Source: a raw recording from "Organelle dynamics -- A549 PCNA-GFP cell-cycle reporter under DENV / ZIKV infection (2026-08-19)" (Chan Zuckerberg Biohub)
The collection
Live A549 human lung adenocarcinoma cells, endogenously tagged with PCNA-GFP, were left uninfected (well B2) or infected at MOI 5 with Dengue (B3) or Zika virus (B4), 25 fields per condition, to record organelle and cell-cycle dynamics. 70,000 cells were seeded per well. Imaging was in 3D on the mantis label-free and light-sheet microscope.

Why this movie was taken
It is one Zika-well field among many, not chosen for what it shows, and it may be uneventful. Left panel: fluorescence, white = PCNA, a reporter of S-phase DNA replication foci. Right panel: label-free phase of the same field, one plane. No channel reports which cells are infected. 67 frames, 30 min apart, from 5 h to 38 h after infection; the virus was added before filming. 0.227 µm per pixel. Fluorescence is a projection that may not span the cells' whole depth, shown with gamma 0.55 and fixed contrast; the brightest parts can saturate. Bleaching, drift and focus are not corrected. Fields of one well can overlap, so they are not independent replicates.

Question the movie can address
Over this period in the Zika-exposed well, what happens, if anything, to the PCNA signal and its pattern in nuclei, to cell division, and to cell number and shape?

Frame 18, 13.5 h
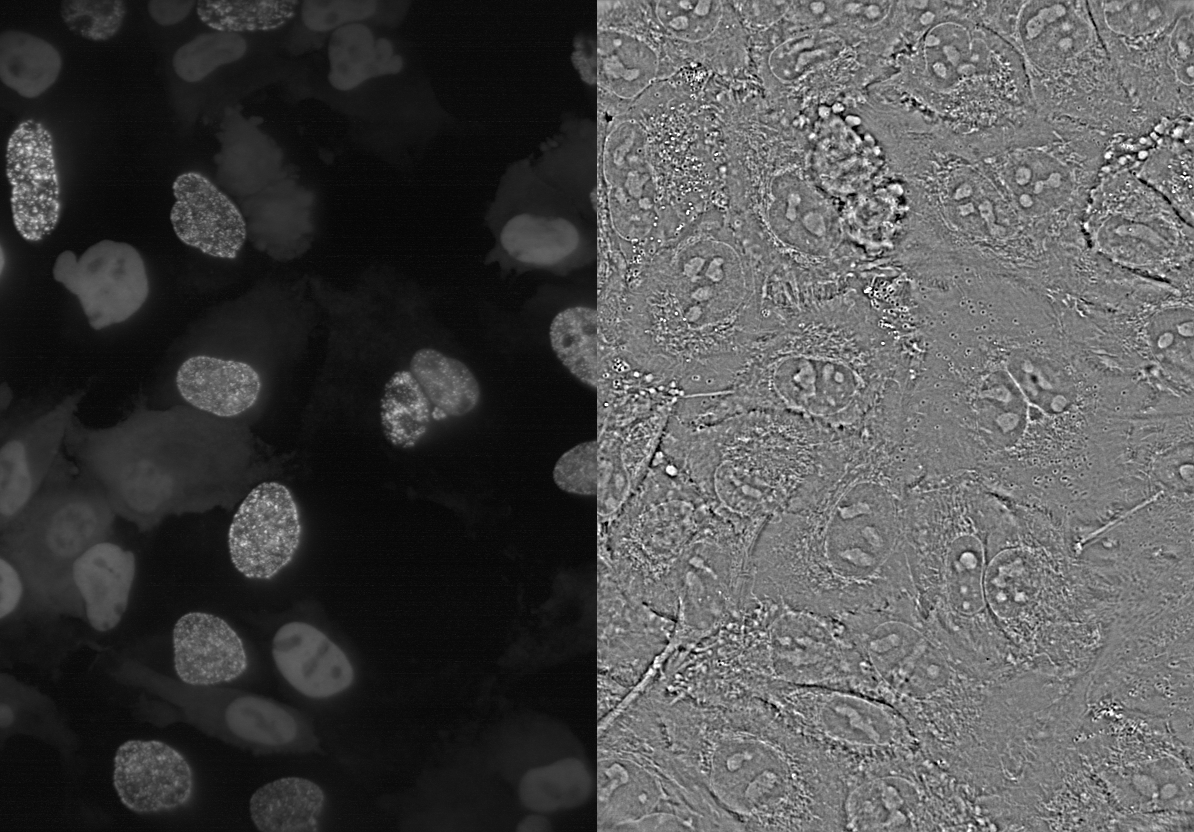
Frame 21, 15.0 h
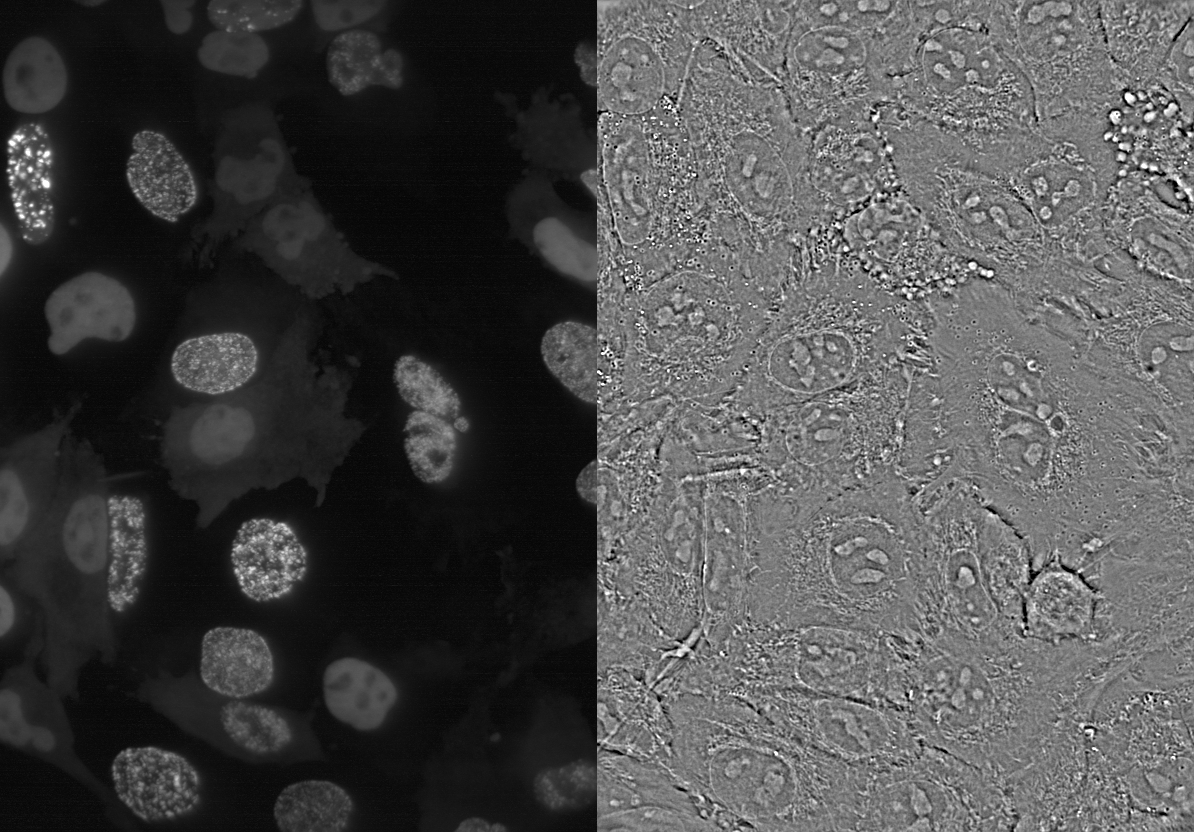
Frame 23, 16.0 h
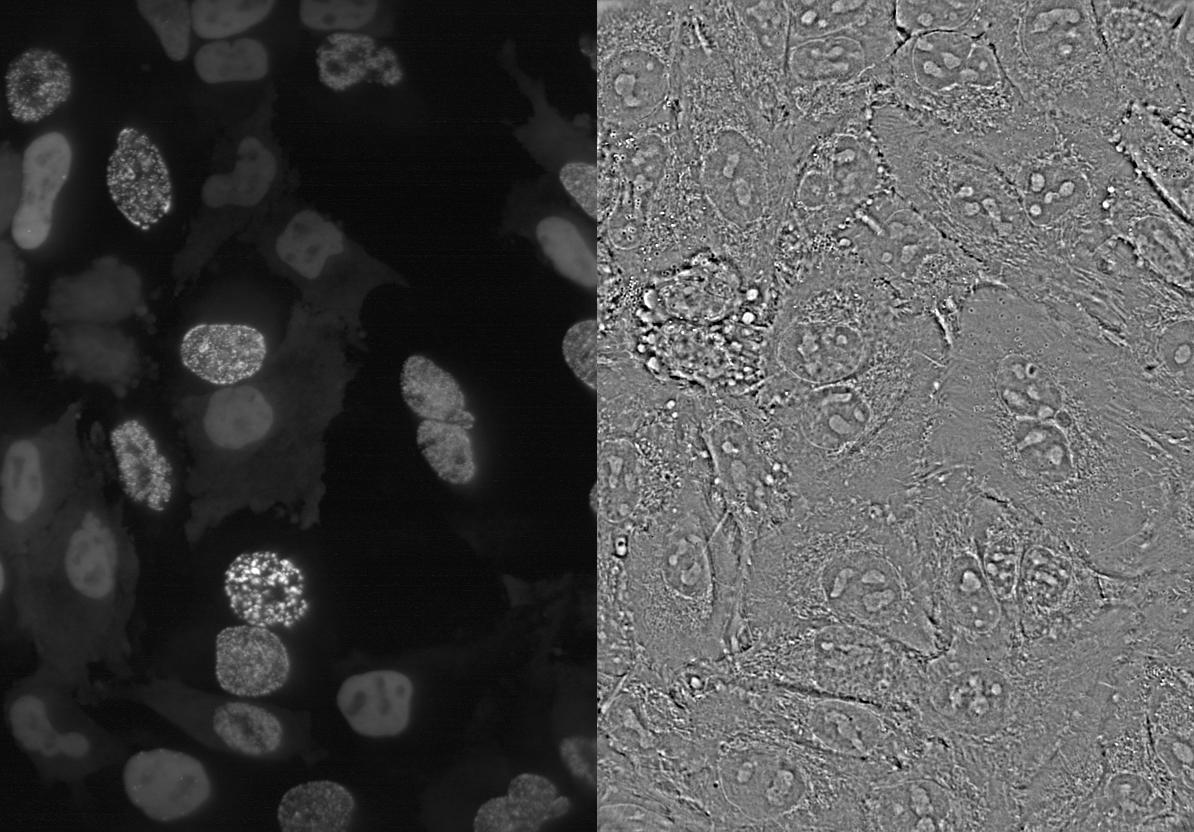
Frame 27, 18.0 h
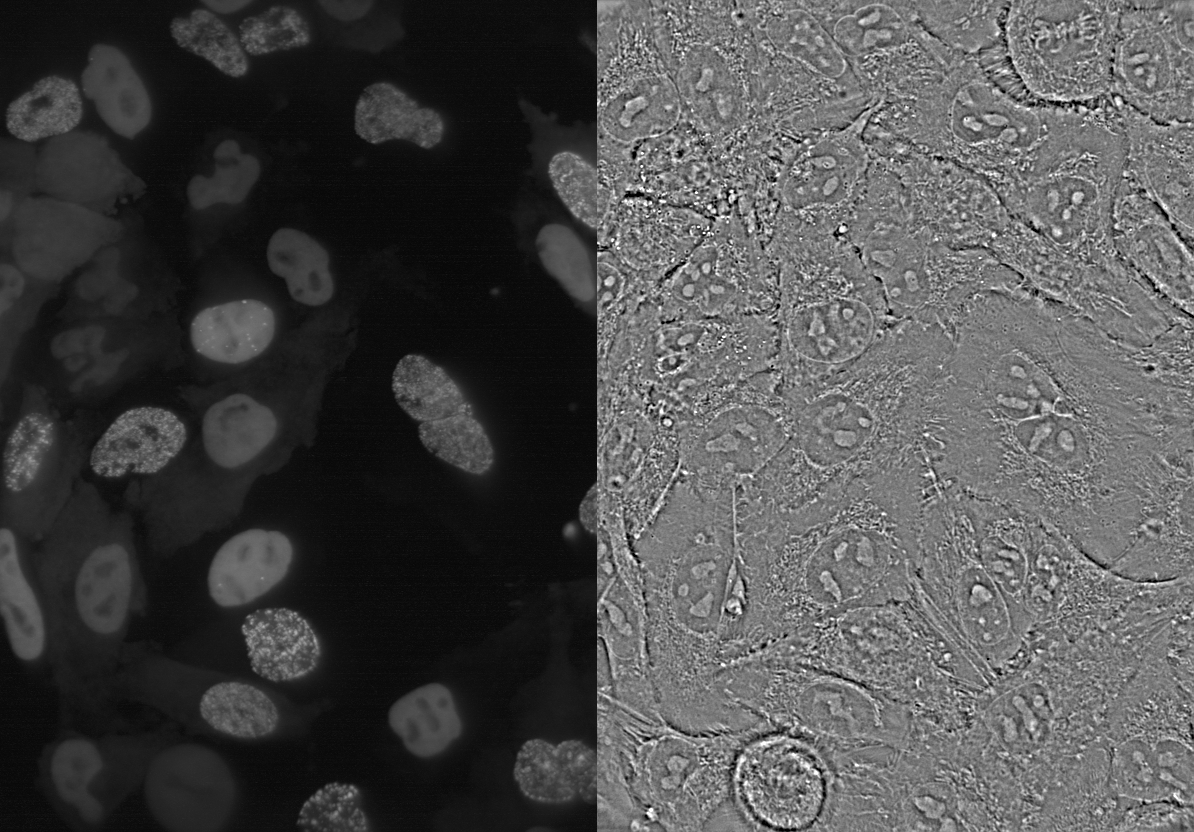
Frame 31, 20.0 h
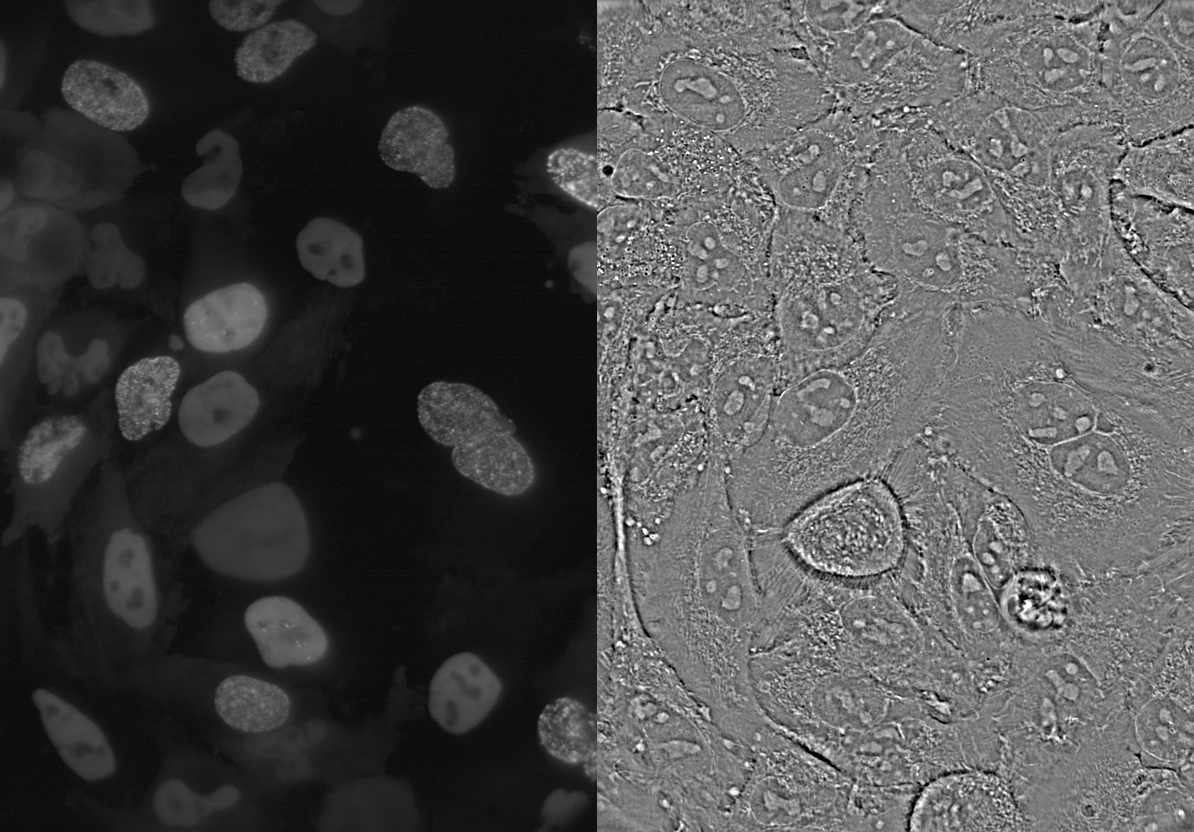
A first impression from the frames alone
Nuclear rebuilding after mitosis seems to worsen with the time of birth. Seen: daughters born at 9 h and 13 h rebuild compact nuclei that confine PCNA, and the 13 h nuclei enlarge. Daughters of the 16 h division have C-shaped, multilobed nuclei. The 20.5 h pair has ribbon- or loop-shaped lobes that stay narrow for hours. The 23.5 h central pair scarcely confines PCNA, and the 30.5-31 h pairs recover only partly. The notes treat nuclear shape and PCNA leakage as separate local oddities; ordered by birth time they may be one declining process: chromosome compaction into one mass, envelope sealing, import and nuclear swelling. Inference: loss of nucleoporins or lamina function during infection could do this, but missegregation, crowding, light dose or inherited nuclear shape could too. The 16 h mother was already indented, and the order is not strictly monotonic, since the 30.5 h pair does better than the 23.5 h pair.

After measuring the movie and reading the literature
Many late-born Zika-well nuclei recapture PCNA slowly
In two of three Zika-well fields, most daughters of divisions after 15 hours had regained little of the replication protein PCNA in their nuclei two hours later, whereas daughters of earlier divisions had; whether infection causes this is untested.

After mitosis a cell must wrap its chromosomes, seal the envelope, rebuild pores and pull proteins such as PCNA back in. The first reader proposed that this worsens with birth time in the Zika well.

Tests that would settle it are missing: infection status per cell, an import reporter, the 3D stack and a blinded count over all fields. What can be counted is this. Two hours after division the nuclear PCNA ratio was low (<=2.3) in 11 of 15 Zika-well divisions from 15 h on and 0 of 9 earlier; at 4 h, 9 of 15 and 0 of 9, against 0 of 9 uninfected. The main movie alone shows the fall (12 divisions, rho -0.63, p=0.028). It looks more like a change near 15-16 h than a steady slope.

Several results go against it. After 20 h, 2 of 3 uninfected divisions are also low at 2 h, one because of crowded neighbours. Field 0068, which has the weakest cells, shows no trend by itself. A second ratio gives no trend in the main movie at 2 h and leans down in controls. A dengue pair born at 6.5 h was slow. General nuclear contrast falls late in 0068, so the defect may not be confined to divided cells.

The shape claim is weaker. Lobed nuclei arise already at 7, 9 and 13.5 h, solidity does not fall significantly in the main movie, and controls lean the same way.

The phase panel adds a clue. In 3 of 5 slow divisions inspected, all in 0068, a rimmed nucleus with nucleoli is visible while PCNA is nearly even across the cell; 2 of those 3 later recover. There, absence of a nucleus is not the explanation. Slow pore assembly, leaky sealing or poor retention could be, and flavivirus protease is reported to damage nucleoporins; this is inference.

The fluorescence is a projection and phase is one plane. Thick cytoplasm over a nucleus could produce part of the effect, although a spread pair in 0068 also lacks contrast. Thirty-minute sampling and display contrast would not create it, since the ratio is taken within one frame.

The nearest paper opened, PMC9093132, reports multilobed nuclei from aberrant mitosis and cytoplasmic PNKP in Zika-infected cells. What remains new is the slow timing of PCNA recapture after division, not found in ten searches, with its cause untested. A blinded count using the archive's nuclear tracks is the next step.

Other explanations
1. Missegregation or failed mitosis. For: lobed nuclei at 7, 16, 20.5 and 21 h; published for Zika. Against as sole cause of leakage: oval, single-rimmed nuclei in 3 of 5 inspected slow divisions. About 25% for the leak, 60% for the shapes; uninfected daughters at 7.5 and 18 h are also lobed.
2. Dying or stressed daughters. For: the well degenerates after 24 h, several late daughters bleb or die, and general nuclear contrast falls in 0068. Against: 2 of 3 phase-confirmed cases regained PCNA. About 30%.
3. Projection: thick, touching daughters put cytoplasm over the nucleus, and a single phase plane could still show a rim. Against: the spread 22 h pair in 0068 lacks contrast. Not excluded; about 20% as main cause, likely a contributor.
4. Field or clone differences and selection. For: 0068 gives only late births and the weakest values, 0017 only early ones, and neither alone shows a significant trend. Against: the main movie alone does. About 25%.
5. Light dose or time in culture. For: 2 of 3 uninfected divisions after 20 h are low at 2 h, and the segmented ratio leans down. Against: 0 of 2 low at 4 h. About 15%.
6. Bleaching or focus. Against: a within-cell ratio with sharp neighbours in the same frame. Under 5%.
Rivals overlap.

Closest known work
Nearest: PMC9093132 (opened, passages). Zika-infected neural progenitors, and less often U-2 OS, Vero and HEK293 cells, develop multilobed and micronucleated nuclei through aberrant mitosis; lobes carry lamin B1, abnormalities appear from 12 hpi, and the repair protein PNKP moves to the cytoplasm. Same: lobed nuclei, a nuclear protein found in cytoplasm. Differs: fixed cells, no timing of nuclear recovery after division. Left as new: only the timing of PCNA recapture after division.
PMC5180086 (opened, passages): live H2B imaging of Zika-infected progenitors; laggards, multipolarity, micronuclei, death of progeny. Differs: no import readout.
PMC7354628 (opened, passages): dengue and Zika alter nucleoporins (TPR, Nup153, Nup98 for Zika) through NS2B3. A possible mechanism; the passages read do not address division.
PMC11429855 (opened, passages): Nup93 or RanGAP1 removal gives rebuilt, import-dead nuclei, but without proper nucleoli, unlike here; no virus.
PMC13288479 (opened, searched words absent).

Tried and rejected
Adaptive outlines for area and solidity traced the whole cell in the weakest cases, so the fixed ring became the main measure; the ring in turn catches crowded neighbours. The first run returned nothing and was redone. Nuclear swelling was not tested because areas were unreliable. One continuous decline joining shape and confinement was rejected: lobed nuclei occur from the earliest births, and the 15 and 22 h divisions in 0068 have oval nuclei with very poor confinement. My earlier wording that neighbouring interphase nuclei keep their PCNA is withdrawn for 0068, where general contrast also fell.

